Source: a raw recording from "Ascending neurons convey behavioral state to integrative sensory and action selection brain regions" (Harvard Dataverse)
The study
The authors screen ascending neurons, which project from the fly's ventral nerve cord to the brain. They image the axons in the neck connective by two-photon microscopy while a tethered adult female Drosophila behaves on a spherical treadmill.

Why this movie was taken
It is one of 50 such videos, one per driver line; different lines label different neurons and are not controls for each other. SS31232 split-Gal4 drives OpGCaMP6f (cyan, calcium) and tdTomato (red, activity-independent); overlap looks whitish. Top: side camera, fly facing right, scale unknown. Bottom: simultaneous axon cross-section, about 0.16 µm/pixel horizontally, vertical scale unknown. White outlines and magenta numbers (0, 1) are burned-in axon ROI marks and can hide signal. Speckle is noise; black margins are probably padding or motion correction. 30 frames/s, 0 to 9.97 s, but the two-photon image updates only about 4.3 times/s. No CO2 puff is recorded. The window (seconds 56-66 of a compressed 150 s video) was picked automatically from fluorescence traces; this is a rendering, not dF/F, so no visible change does not mean no activity.

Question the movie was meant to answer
What does the fly do, and does fluorescence in the marked axons change in relation to its behavior?

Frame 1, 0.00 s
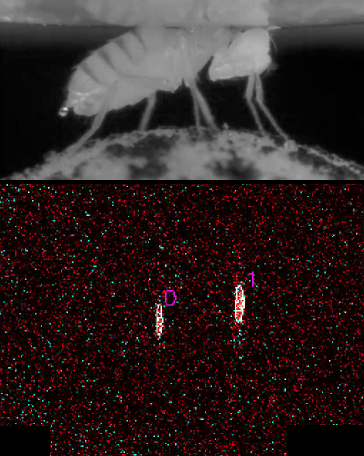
Ascending neurons carry information from the ventral nerve cord, which houses the leg and abdominal motor circuits, up through the neck connective to the brain. Their signals can tell the brain what the body is doing, such as walking, resting or grooming. SS31232 labels a small set of these cells, and the two marked axon profiles in the neck, 0 and 1, are probably a left-right pair, although the cross-section alone cannot prove it. When spikes reach an axon, calcium enters through voltage-gated channels, and OpGCaMP6f brightens as it binds that calcium, then fades over a longer time than the spikes last. tdTomato does not follow calcium, so it shows where the axon is and helps separate real activity from movement of the tissue. The experiment asks whether calcium in these axons rises and falls with the tethered fly's behavior.

At this moment the fly is supporting itself on the ball, with its forelegs planted below the head and the other visible legs reaching down to the surface. This posture fits standing, but one frame cannot exclude a pause within a step. Both axons show mainly tdTomato with little OpGCaMP6f, which suggests low calcium, although the outlines cover much of each profile and the image is noisy.

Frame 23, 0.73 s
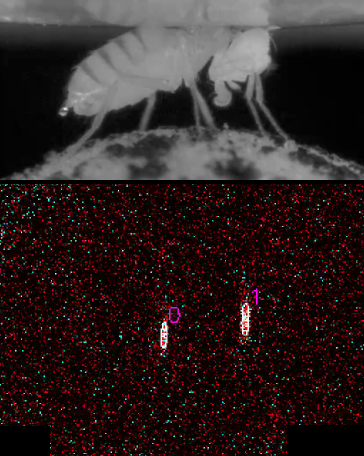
The fly has extended its proboscis while standing still. The mouthparts begin to bulge beneath the head at 0.37 s, are well unfolded by 0.50 s, and remain out. All visible legs keep their footholds, which supports the earlier reading of standing. In other work, motor neurons in the brain's subesophageal zone drive this movement, lifting the rostrum and then unfolding the haustellum (PMC5315463). No food is visible, so the extension is probably spontaneous.

Around the onset both axons move the same way in depth within the neck, axon 1 clearly farther than axon 0, and the gap between them widens; they then move partly back while the proboscis is still out. Head muscles or internal pressure probably displace and deform the connective; the shift itself is not evidence of firing. The shifted image is already on screen at 0.30 s, just before the bulge, but an axon image stays up for about 0.23 s and may have been collected during that time, so the order is not resolved.

Neither axon shows a clear OpGCaMP6f rise that outlasts the noise. The published study linked this line to repeated proboscis extensions, with calcium building over many of them, so one extension may be too little to produce a visible change.

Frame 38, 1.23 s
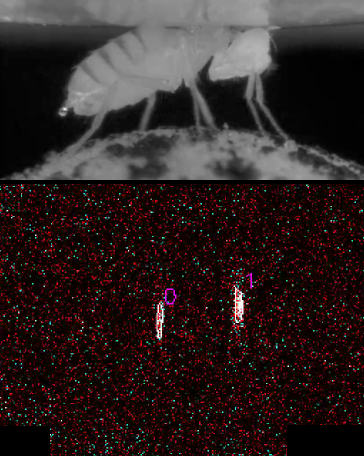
The fly has ended its first proboscis extension and gone back to quiet standing. The proboscis is still out at 0.90 s, mostly folded by 1.00 s and tucked against the head by 1.07 s, so the mouthparts were out for roughly 0.6 s and retracted within about a tenth of a second. In other work, retraction is active, with separate motor neurons driving muscles that fold the haustellum and pull in the rostrum. The legs keep their footholds throughout, so this was a head movement without stepping.

Both axons jump together as the proboscis folds, then settle slightly by 1.23 s. A second shared shift, now timed to retraction, strengthens the idea that proboscis movement mechanically tugs the neck connective. Axon 1 looks a little fuller and paler at the end, but this is a single two-photon image, partly hidden by its outline, and axon 0 does not clearly match it. A calcium rise is possible but not established.

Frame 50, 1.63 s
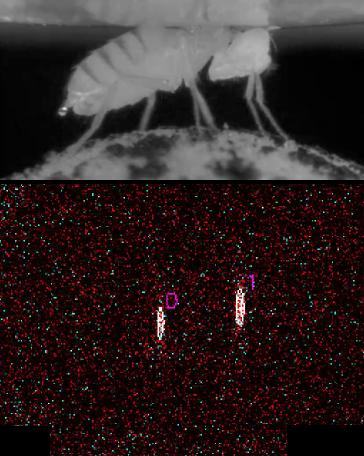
The fly stays in quiet standing, with its proboscis tucked away and every visible foothold unchanged, so the axons can be read for a moment without the pull of a head movement. The neck connective is nearly at rest too: both profiles drift slightly in the same direction at the single two-photon update in this interval and then hold, which fits tissue settling after retraction.

Axon 1 has lost the paler, fuller look noted at 1.23 s, and tdTomato again dominates what can be seen inside its outline, as in axon 0. In other work, GCaMP6f signals in fly axons usually take several tenths of a second or more to fade, so a loss within one update weakens the case for a calcium rise. The pale patch was more likely noise, movement or the outline itself, although a small, brief response cannot be excluded. One proboscis extension therefore left no clear lasting calcium signal here.

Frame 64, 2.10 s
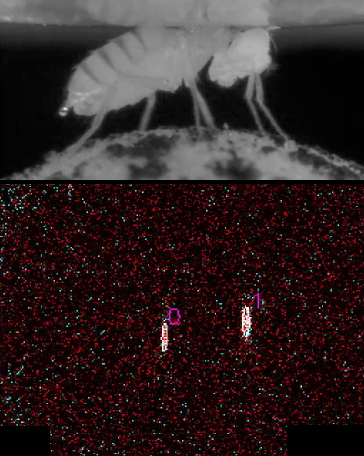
The fly has begun a second proboscis extension, so the first was not an isolated event. The mouthparts start to swell beneath the head at about 1.93 s and bulge clearly by 2.03 s, roughly 1.6 s after the first extension began and 0.9 s after it was retracted. The movement is weaker so far: by 2.10 s there is only a rounded bulge, whereas the first extension had unfolded after a similar delay. The legs keep their footholds, so the proboscis motor system in the brain is again acting without stepping. Such repeats fit the bouts of extension linked to this line in the published study, though two do not yet establish a rhythm.

Both axons shift together in the two-photon image that appears at 1.93 s, as extension starts. This repeats the earlier coupling and supports a mechanical pull on the neck connective. The OpGCaMP6f specks at the edge of axon 1 are no stronger than the surrounding noise, and tdTomato still dominates. Only one axon image covers this extension so far, too little to judge a slow calcium rise.

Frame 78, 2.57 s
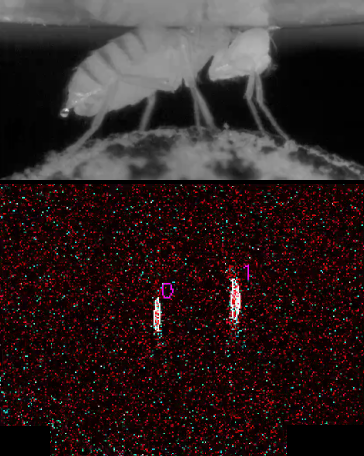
The fly ends its second proboscis extension, which was only partial, and returns to quiet standing. The mouthparts form a rounded bulge through about 2.27 s but never unfold into the long shape of the first extension; they draw in from 2.33 s and are flat against the head by about 2.43 s. The rostrum probably swung out while the haustellum stayed largely folded. In other work, separate motor neurons control these two steps and can act independently (PMC5315463), so the motor system can produce a reduced cycle. It lasted about 0.5 s, somewhat shorter than the first, with every visible foothold fixed.

Both axons move together in each of the two new two-photon images, first while the bulge is out and again as it folds. Even this small movement therefore appears to pull on the neck connective. Axon 1's profile also looks longer, probably because the tissue moved or tilted during scanning. Faint OpGCaMP6f specks extend below both axons in the latest image, while tdTomato extends above axon 1. A small calcium rise is possible, but one image taken during movement cannot establish it, so a later, stiller image would be a better test.

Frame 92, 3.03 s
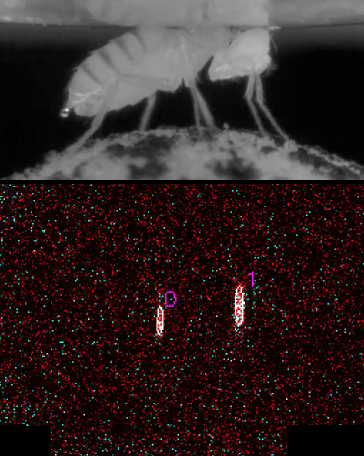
The fly rests between proboscis extensions, standing quietly with its mouthparts tucked and every visible foothold unchanged. About 0.6 s has passed since the second retraction, less than the 0.9 s pause between the first two extensions, so this rest does not yet show whether the bout has ended.

With the head still, the neck connective settles. Both axons shift together in the first new two-photon image, then barely move in the second, and axon 1's profile becomes shorter than it was during retraction. This supports the earlier suggestion that tissue movement during scanning stretched it.

These stiller images also provide the test proposed at 2.57 s. The OpGCaMP6f specks below the axons do not persist as a bright signal, and those briefly seen above axon 1 also thin out by the second image, while tdTomato still dominates inside both outlines. A calcium rise is therefore not supported after two extensions, though a small or slowly building one could be hidden by the noise and outlines.

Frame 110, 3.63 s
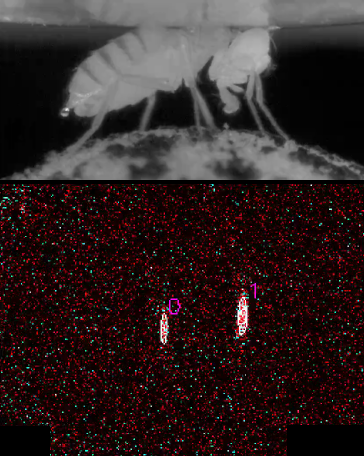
The fly begins a third proboscis extension, so the rest at 3.03 s was a pause within a bout. The mouthparts are still tucked at 3.23 s, partly unfolded at 3.33 s and fully extended from 3.43 s through the current frame, while every visible foothold stays fixed. Extensions have now begun about 1.6 and then 1.4 s apart, suggesting a loose rhythm. The brain's proboscis motor circuit is probably driving it, since no food is visible.

Both axons barely move while the proboscis is tucked, shift together in the image that appears as it unfolds, then move partly back while it remains out. This repeats the first extension's pattern and strengthens the case for mechanical coupling to the neck connective.

OpGCaMP6f shows no clear rise in either axon. Axon 1 looks paler during the shift, but its shorter profile is largely covered by the outline, and tdTomato is prominent inside it again at 3.63 s. A slow build-up across extensions remains possible but is not visible.

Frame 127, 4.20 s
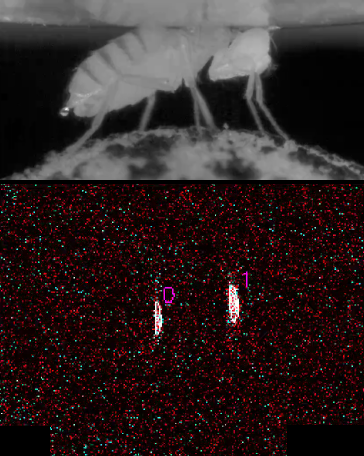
The fly completes its third proboscis extension and returns to quiet standing, with every visible foothold unchanged. The mouthparts are still out at 3.73 s, begin pulling in by 3.83 s, are mostly folded at 3.93 s and tucked by about 4.03 s. The extension lasted about 0.7 s and reached full length, close to the first and longer than the partial second, so the brain's proboscis motor circuit repeats a similar cycle but varies its length and reach.

The axons move slightly apart as retraction begins. Once the proboscis is tucked, both jump in the same direction, axon 1 farther than axon 0. Unequal movement suggests that the neck tissue is rotating or deforming rather than simply sliding, again a mechanical effect of the head.

Axon 0 looks paler during retraction and axon 1 paler afterwards, with OpGCaMP6f specks along its edge. A small calcium rise in axon 1 is possible, but narrowed profiles, outlines and movement could produce the same look. Images with the head still should show whether it persists.

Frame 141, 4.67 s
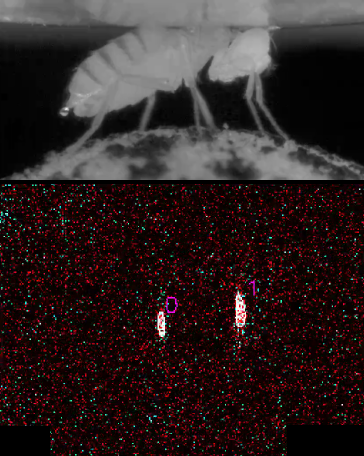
The fly rests after its third proboscis extension, standing with every visible foothold unchanged. The mouthparts stay tucked through about 4.60 s, and the lower edge of the head looks slightly fuller at 4.67 s. Since the third extension began about 1.4 s earlier, this could be the start of a fourth, but the change is too small to be sure.

The neck connective is still settling although the head is still. In the first new two-photon image axon 1 moves farther than axon 0, widening the gap between them, and in the next it moves partly back. This fits deformed tissue relaxing after retraction and supports the unequal movement noted at 4.20 s.

Axon 1 remains pale while narrowed, but tdTomato dominates inside it again once its profile widens, so its paleness probably came from the outline. Axon 0 then becomes short and pale, with OpGCaMP6f around it somewhat above its earlier level. That is a single image in which the outline nearly fills the profile, so a lasting calcium rise after three extensions is not yet supported.

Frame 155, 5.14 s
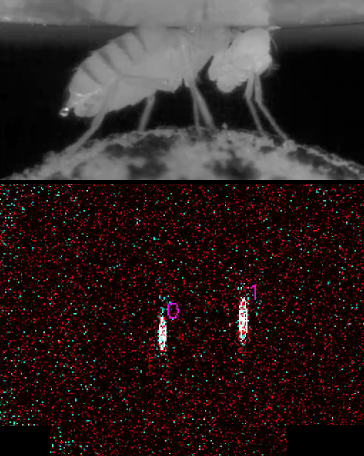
The fly makes a fourth proboscis extension and has nearly finished retracting it, while every visible foothold stays fixed. The slight fullness at 4.67 s was therefore its start. The mouthparts unfold by 4.73 s, stay out from 4.83 to 4.97 s, and are mostly folded at 5.14 s. Onsets again fall about 1.4 s apart, strengthening the case for a rhythmic motor program.

Both axons shift together as extension begins, axon 1 farther, then move partly back while the proboscis is still out. A small spot carrying some tdTomato appears away from the axons in the first new image and is gone in the next. Labelled tissue probably moved briefly through the imaging plane. A connective cross-section of this kind shows depth and width directly (PMC6197219), so this would mean that the neck also moves along the body axis.

OpGCaMP6f now mixes with tdTomato inside axon 0, with a few specks above it, and axon 1 also looks paler. Axon 0 was already pale in the last image before this extension, so this could be an early calcium rise, clearer in axon 0, but both images catch a narrow profile.

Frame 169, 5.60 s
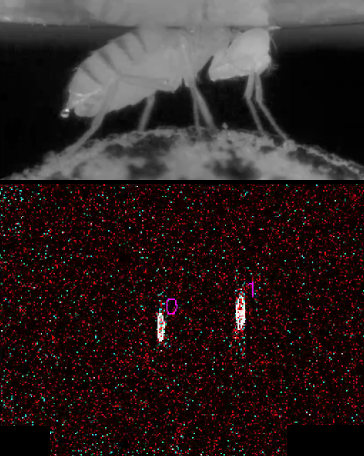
The fly completes its fourth proboscis extension and returns to quiet standing, with every visible foothold unchanged. The mouthparts are still folding at 5.14 s, only slightly bulged at 5.20 s and flat against the head by 5.27 s. The proboscis motor program has thus run another cycle, this one just under 0.6 s. If the 1.4 s spacing holds, a fifth extension should begin near 6.0 to 6.1 s.

As the proboscis folds, both axons jump in the same direction and come closer together. Once it is tucked, they move partly back and the gap widens again. The changing gap supports brief deformation of the neck tissue during retraction, followed by relaxation.

The possible calcium rise noted at 5.14 s persists in axon 0 but does not grow. OpGCaMP6f around axon 0 stays roughly one and a half times its level during the first three extensions in both new images, although the axon changes position between them, and tdTomato around it is no brighter. This is the longest run of raised signal so far and a candidate for a small response. Axon 1 shows no comparable gain.

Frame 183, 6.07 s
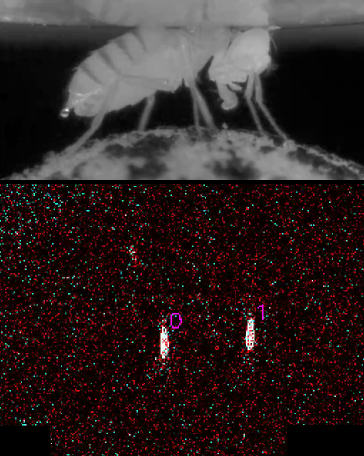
The fly launches a fifth proboscis extension, slightly earlier than I predicted. The head's lower edge begins to bulge at 5.84 s, and the mouthparts are partly unfolded at 5.90 s and fully out by 6.00 s, with every visible foothold fixed. Onsets have now been about 1.6, 1.4, 1.4 and 1.2 s apart, so the brain's proboscis motor circuit may be speeding up slightly, mainly by shortening the rests.

Before the extension, with the head still, tdTomato is clear inside both axons, which weakens the case for a lasting response in axon 0. As the proboscis unfolds, both axons shift together, axon 1 farther. A small spot carrying both labels reappears away from them, as in the fourth extension, and OpGCaMP6f-channel speckle thickens in one corner of the field, so the same movement probably brings other tissue into the imaging plane. Both axons then look paler inside, but this is again a single image taken during movement, so a calcium rise remains possible rather than shown.

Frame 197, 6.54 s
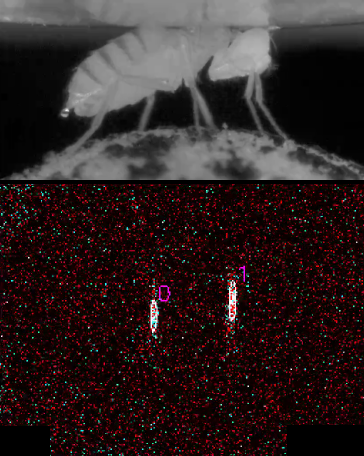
The fly completes its fifth proboscis extension and returns to quiet standing, with every visible foothold unchanged. The mouthparts are still out at 6.24 s, fold from 6.30 s and are tucked by 6.47 s, about 0.6 s after the extension began. Complete cycles so far have lasted about 0.5 to 0.75 s and rests about 0.6 to 0.9 s, so the brain's proboscis motor circuit varies both.

Both axons move partly back while the proboscis is out, and the extra labelled spot disappears, supporting a brief passage of other tissue through the imaging plane. They then shift together again during retraction.

tdTomato is clear inside axon 1 in both new images, so its paleness at 6.07 s did not persist. Axon 0 gains OpGCaMP6f specks inside and along its edge as the proboscis folds, as it did during the fourth retraction. This could be a small calcium rise late in each cycle, or retraction moving the axon relative to the imaging plane. One unchanged image covers the period from 6.37 to 6.54 s, so persistence remains untested.

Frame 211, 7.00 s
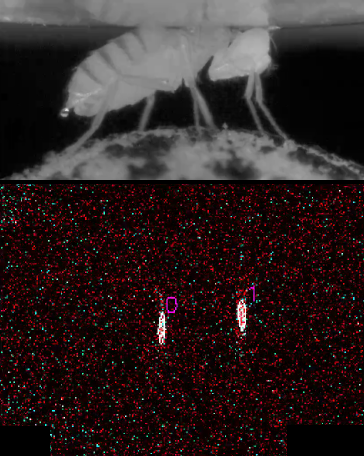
The fly rests after its fifth proboscis extension, with the mouthparts tucked and every visible foothold unchanged. The proboscis motor circuit has been quiet for about half a second since retraction. No sixth extension is visible 1.1 to 1.2 s after the fifth began, so the bout may be continuing at its usual spacing or ending.

Both axons make one more large shared shift in the first new two-photon image, although the head already looks still, then barely move in the next. The neck tissue is probably relaxing after retraction, with the slow image updates blurring the exact timing.

These stiller images test the possible late-cycle response in axon 0. OpGCaMP6f still marks its edge and lower end in the first new image, after the axon has shifted, and falls to near its early level in the second. A small calcium rise lasting a few tenths of a second fits this, though noise and movement remain possible. Axon 1 is filled by tdTomato, and the faint OpGCaMP6f trail below it disappears by the next image. OpGCaMP6f around axon 0 has been higher on average since the fourth extension than before it, but it keeps falling back rather than climbing steadily.

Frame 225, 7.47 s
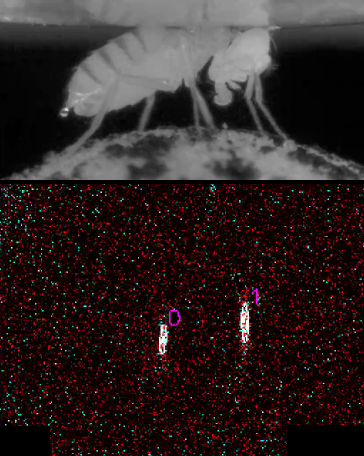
The fly makes a sixth proboscis extension, so the rest at 7.00 s was another pause within the bout. The mouthparts still look tucked at 7.07 s, are partly unfolded at 7.17 s and stay well out from 7.24 s through the current frame, with every visible foothold fixed. This onset comes about 1.3 s after the fifth, so the brain's proboscis motor circuit keeps its rhythm without the further speeding up I had suggested.

Both axons shift together in the image that appears at 7.07 s, just before unfolding is obvious, and axon 1 also moves away from axon 0. Early head muscle contraction could already be pulling on the neck. However, each image stays on screen for about 0.23 s and may have been collected during that time, so the shift could equally belong to the unfolding itself. A faint labelled spot again appears away from the axons, then vanishes as both axons move partly back.

OpGCaMP6f specks around axon 1 during the shift thin slightly in the next image, where tdTomato shows inside its outline and beyond its ends. Axon 0 keeps only a few specks. Tissue movement explains this better than a calcium rise.

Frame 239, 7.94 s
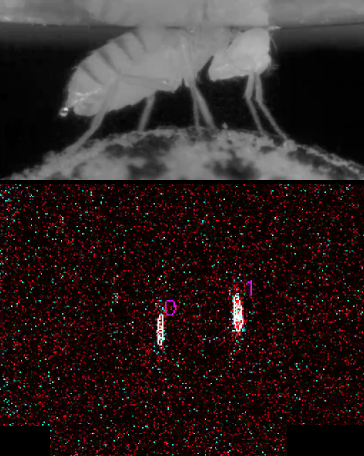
The fly completes its sixth proboscis extension and returns to quiet standing, with every visible foothold unchanged. The mouthparts begin folding by 7.54 s, are nearly in at 7.64 s and tucked by 7.70 s, just over half a second after unfolding began. The proboscis motor circuit has again run a full cycle, one of the shorter ones in this bout.

During retraction both axons shift together, and their profiles tilt, with axon 1 also shortening. Once the proboscis is tucked they shift again, become upright and longer, and come slightly closer together. This fits the neck tissue twisting and then relaxing. A faint labelled spot appears beyond axon 0, now after retraction rather than at onset, so other tissue is probably still crossing the imaging plane.

Axon 1 then looks wider and paler in its lower half, with OpGCaMP6f specks along its edges, while axon 0 has a few specks above it. A small calcium rise is possible, especially in axon 1, but tdTomato also remains inside it, and this is one image taken after a large shift. Similar paleness in axon 1 after earlier retractions faded within an update.

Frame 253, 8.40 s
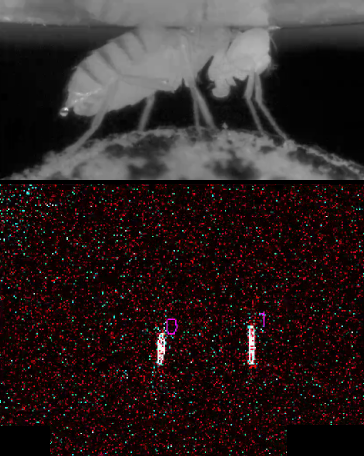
The fly begins a seventh proboscis extension after a short rest, with every visible foothold unchanged. The mouthparts still look tucked at 8.24 s, are partly unfolded at 8.34 s and bulge clearly below the head by 8.40 s. This onset comes about 1.2 s after the sixth, so the brain's proboscis motor circuit is probably still running the same loose rhythm.

Both axons barely move during the rest, then shift together in the image that appears at 8.24 s, and axon 1 moves away from axon 0. The sixth onset showed the same order, axons first and unfolding second, but this image remains on screen until after unfolding begins, so the order may reflect when the image was collected rather than early muscle contraction. Thicker OpGCaMP6f-channel speckle in one corner, also seen at the fifth onset, again suggests other tissue entering the imaging plane.

In the stiller image, tdTomato is clear inside and above axon 1 and its OpGCaMP6f edge specks have thinned, so the possible rise at 7.94 s did not build. A few specks near the top of axon 0 after the shift are too sparse to show a response.

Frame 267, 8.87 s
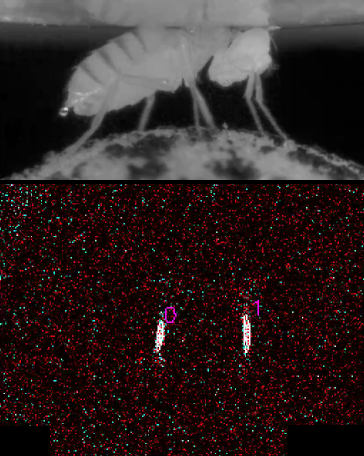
The fly has nearly completed its seventh proboscis extension, with every visible foothold unchanged. The mouthparts are out from 8.47 to 8.64 s, reaching less far than in most of the earlier full extensions, start folding by 8.70 s and still leave a slight bulge under the head at 8.87 s, about 0.6 s after unfolding began. The brain's proboscis motor circuit therefore varies the reach of its cycles as well as their length.

As the proboscis reaches its farthest point, both axons shift together and come closer, with axon 1 moving farther and its profile shortening. When folding begins, they move in opposite directions, the gap widens and axon 0 tilts. Opposite movement is a clear sign that the neck tissue rotates or deforms rather than only sliding.

OpGCaMP6f specks beyond both ends of axon 1 during the shift thin below it in the next image, while more appear around and below axon 0. tdTomato remains visible inside both outlines, so no sustained calcium rise is evident. The image is unchanged from 8.70 s, leaving the period after retraction untested.

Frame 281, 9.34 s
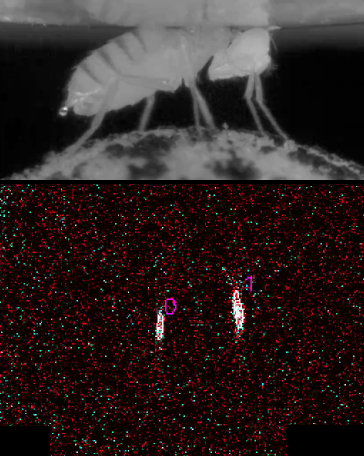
The fly rests after its seventh proboscis extension, standing with every visible foothold unchanged. The head's lower edge is still slightly full at 8.87 s and flat by 8.94 s, so retraction is complete. The proboscis motor circuit is now between cycles; at its usual spacing, an eighth extension would begin near 9.5 to 9.7 s.

Both axons jump together in the image that appears as the proboscis tucks, axon 1 farther, and the gap narrows. In the next they move only slightly back while axon 1 tilts, again fitting twisted neck tissue relaxing.

Axon 1 looks wider and paler in both new images, with OpGCaMP6f specks first around both ends and then mainly above it. Axon 0 is paler in the first image and keeps a few specks at its edge. OpGCaMP6f around axon 1 is above its level in the first extensions in both images, most strongly in the first, while tdTomato around it is no brighter. This lasts longer than most earlier paleness and fits a small calcium rise, but the dense outline covers much of axon 1 and two images are few, so it is not established.

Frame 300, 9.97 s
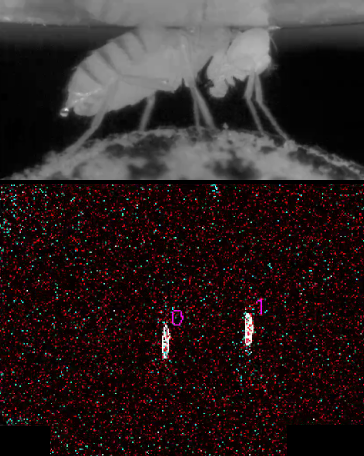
The fly begins an eighth proboscis extension, with every visible foothold unchanged. The mouthparts are still tucked at 9.67 s, bulging by 9.77 s and well unfolded at 9.97 s. This onset comes about 1.5 s after the seventh, later than I predicted. Eight onsets now average about 1.3 s apart, so the movie shows a loosely rhythmic bout during standing, probably driven by the brain's proboscis motor circuit.

In the image that appears by 9.67 s both axons shift, the gap widens and axon 1 lengthens and tilts, as if the tissue moved during scanning. They shift together again as the mouthparts emerge, and axon 1 shortens and straightens. OpGCaMP6f-channel speckle again thickens in one corner and at the field's edge, fitting other tissue entering the imaging plane.

Axon 1 stays wide and pale through 9.54 s, and OpGCaMP6f around both axons is still high in the stretched image at 9.67 s, then falls, sharply in axon 0. This extends the possible calcium rise noted at 9.34 s. Across the bout, OpGCaMP6f just outside both outlines ends about a third above its level in the first quarter, and its ratio to tdTomato inside them also rises, while tdTomato stays level or falls. A small, slow calcium build-up is therefore likely, though uneven and not locked to single extensions; movement and the outlines keep it from being certain.

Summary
Ascending neurons carry signals from the ventral nerve cord to the brain. OpGCaMP6f reports calcium in the two marked axons, while tdTomato shows where they are. Throughout the movie the fly stands with its visible legs planted and repeatedly extends its proboscis. Seven cycles begin near 0.4, 1.9, 3.3, 4.7, 5.9, 7.1 and 8.3 s, and an eighth starts near 9.8 s and is unfinished at the end. The second is only partial: the mouthparts bulge but do not unfold. Extensions last roughly 0.5-0.75 s, rests 0.6-0.9 s, and onsets are about 1.2-1.6 s apart. In other work, brain motor neurons and head muscles drive this movement (PMC5315463), and no food is visible here, so the bout is probably generated internally.

Both axons shift during every cycle, mainly in depth, and move partly back, sometimes unequally or in opposite directions. Proboscis movement therefore probably pulls on and deforms the neck connective. OpGCaMP6f never brightens strikingly, but it creeps up: around both axons it is about a third higher in the last quarter of the movie than in the first, while tdTomato stays level or falls.

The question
The movie answers this partly. The behavior is clear: a standing fly performs a bout of proboscis extensions, shown by the mouthparts out at 7.47 s, tucked at 2.57 s, folding at 5.14 s and emerging again at 9.97 s. No calcium change is locked to single extensions; much of the paleness that comes and goes follows movement, outlines and noise. A small, slow rise across the bout is likely. It is uneven: axon 0 is raised at about 4.5-5.6 s and again late, and axon 1 at about 8.9-9.9 s, but images in between fall back. The rise appears both inside and just outside the outlines and not in nearby background, and fits the build-up over many extensions that the published study linked to this line. It remains one bout in one fly, without raw traces, and with no walking or grooming for comparison.

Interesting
First, the motor circuit can run a reduced cycle. The second extension keeps the rhythm but the haustellum probably stays folded, and the seventh reaches less far than most of the other full ones. Separate motor neurons move the rostrum and haustellum (PMC5315463), so the circuit may keep its timing while recruiting fewer of them. I am sure of the smaller movement, not of its cause. Recording or silencing those motor neurons could test this. The bout might also resemble the rhythmic proboscis extensions of sleeping flies, though these also occur in waking flies (PMC10881036); a longer record of immobility and arousal threshold would test that guess.

Second, the shifted axon image appears before unfolding is obvious at the first, sixth, seventh and eighth onsets. Head muscles or pressure might load the neck early. But each image stays on screen for about 0.23 s, and axon position matches the proboscis best about 0.2 s after the image appears, so the lead may only reflect when the image was collected. Confidence in a true lead is low. Faster imaging with muscle recordings would test it.

Third, the slow OpGCaMP6f rise could let these neurons tell the brain how much extension has recently occurred, rather than reporting each movement. Movement through the imaging plane and outline coverage are the main alternatives, although level or falling tdTomato argues against a simple movement effect. Confidence is moderate for the rise and low for this meaning. Outline-free, tdTomato-normalized traces from many bouts, with a calcium-insensitive control, would separate these.

